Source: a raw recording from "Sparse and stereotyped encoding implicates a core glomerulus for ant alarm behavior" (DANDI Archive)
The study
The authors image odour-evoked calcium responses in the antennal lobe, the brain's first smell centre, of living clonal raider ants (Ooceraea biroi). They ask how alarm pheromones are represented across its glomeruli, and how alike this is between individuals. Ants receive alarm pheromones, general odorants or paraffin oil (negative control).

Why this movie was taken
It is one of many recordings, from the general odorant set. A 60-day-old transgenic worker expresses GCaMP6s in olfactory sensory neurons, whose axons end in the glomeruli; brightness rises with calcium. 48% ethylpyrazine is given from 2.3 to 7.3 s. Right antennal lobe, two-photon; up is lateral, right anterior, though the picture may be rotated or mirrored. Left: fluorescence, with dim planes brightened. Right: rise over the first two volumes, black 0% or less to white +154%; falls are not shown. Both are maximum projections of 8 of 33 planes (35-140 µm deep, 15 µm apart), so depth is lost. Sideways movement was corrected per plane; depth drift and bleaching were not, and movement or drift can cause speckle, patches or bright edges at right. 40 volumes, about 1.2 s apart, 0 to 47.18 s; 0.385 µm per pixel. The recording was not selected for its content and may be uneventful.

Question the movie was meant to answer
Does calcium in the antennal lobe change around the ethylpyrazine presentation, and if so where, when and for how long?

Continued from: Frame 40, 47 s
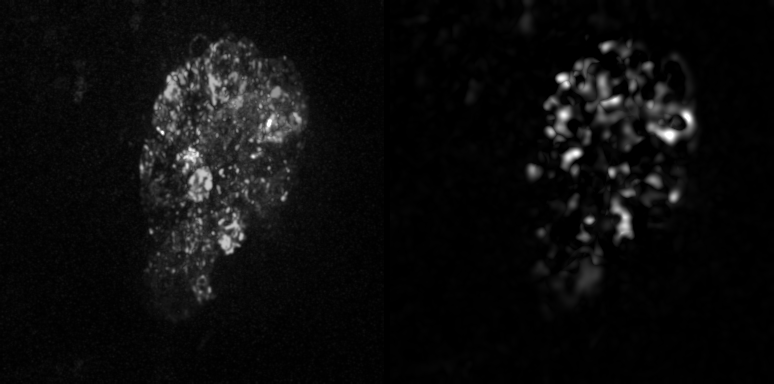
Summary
Olfactory sensory neurons send axons from the antenna to the antennal lobe, where those sharing a receptor generally converge on one glomerulus. Odour-driven spikes let calcium into their terminals and trigger transmitter release. GCaMP6s reports this sensory input, not the lobe's output.

At 0 s several glomeruli appear as labelled rings and no whole glomerulus stands out in the rise map. Patchy rises at 4-5 s, during ethylpyrazine, partly reverse at 6 s and come with changed glomerular outlines, so the lobe probably moved in depth. Similar cycles follow, with large excursions at 30 and 34-35 s, partial restoration at 12, 25-29, 31-33 and 36 s, and renewed drift from 38 to 47 s. Beneath this movement two anterior glomeruli brighten from about 7-8 s, one anterolateral and one anterior-medial. They stand out whenever the resting anatomy returns at 12, 25-29 and 31-33 s; at 36 s mainly the anterolateral one does.

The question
Calcium probably does change, in two glomeruli. Up to 6 s neither is clearly brighter than the rest of the lobe allows for. At 8 s, with the anatomy as at 5 s, the anterolateral core is about 20% and the anterior-medial site about 30% brighter, so the rise starts near odour offset at 7.3 s. At 28-33 s, with the anatomy as at 1 s, they are still about 55-65% and 45-55% brighter, while most of the lobe is unchanged. By 46 s the anterolateral core has partly declined and the anterior-medial excess is gone. The response thus lasts roughly 30 s or more, and in the anterolateral glomerulus to near the end.

Another ethylpyrazine recording of this ant lights the same two regions from about 8-10 s, into the last ten seconds, while an ethanol recording of it shows no lasting rise at either. In two other ants ethylpyrazine also brightens an anterolateral glomerulus for the rest of the recording. Most other rises here follow displacement. Exact onset and amplitude are uncertain, and weak or brief responses elsewhere could be hidden.

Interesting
1. The two glomeruli stay bright long after a 5 s pulse. Odour lingering in the delivery line or on the antenna, slow receptor shut-off or slow calcium clearance could each do this. Confidence in raised calcium is fairly high, in its cause low. Measuring odour at the antenna, shorter pulses and paraffin oil trials would help separate them.

2. The lobe repeatedly departs from and returns toward its resting anatomy, sometimes within one volume. Muscle contraction, gut movement or haemolymph pumping could move it; odour might add to this. I am fairly confident of movement, but not of its cause. Faster imaging with simultaneous video of the antennae and body, across odour and control trials, would test this.

3. Several glomeruli look like rings around dim cores at 0 s. Sensory terminals may occupy the rim, with other neurons' processes in the core. Confidence is moderate, because projection hides depth. High-resolution stacks with synaptic and projection-neuron labels, or electron microscopy, would show the arrangement.

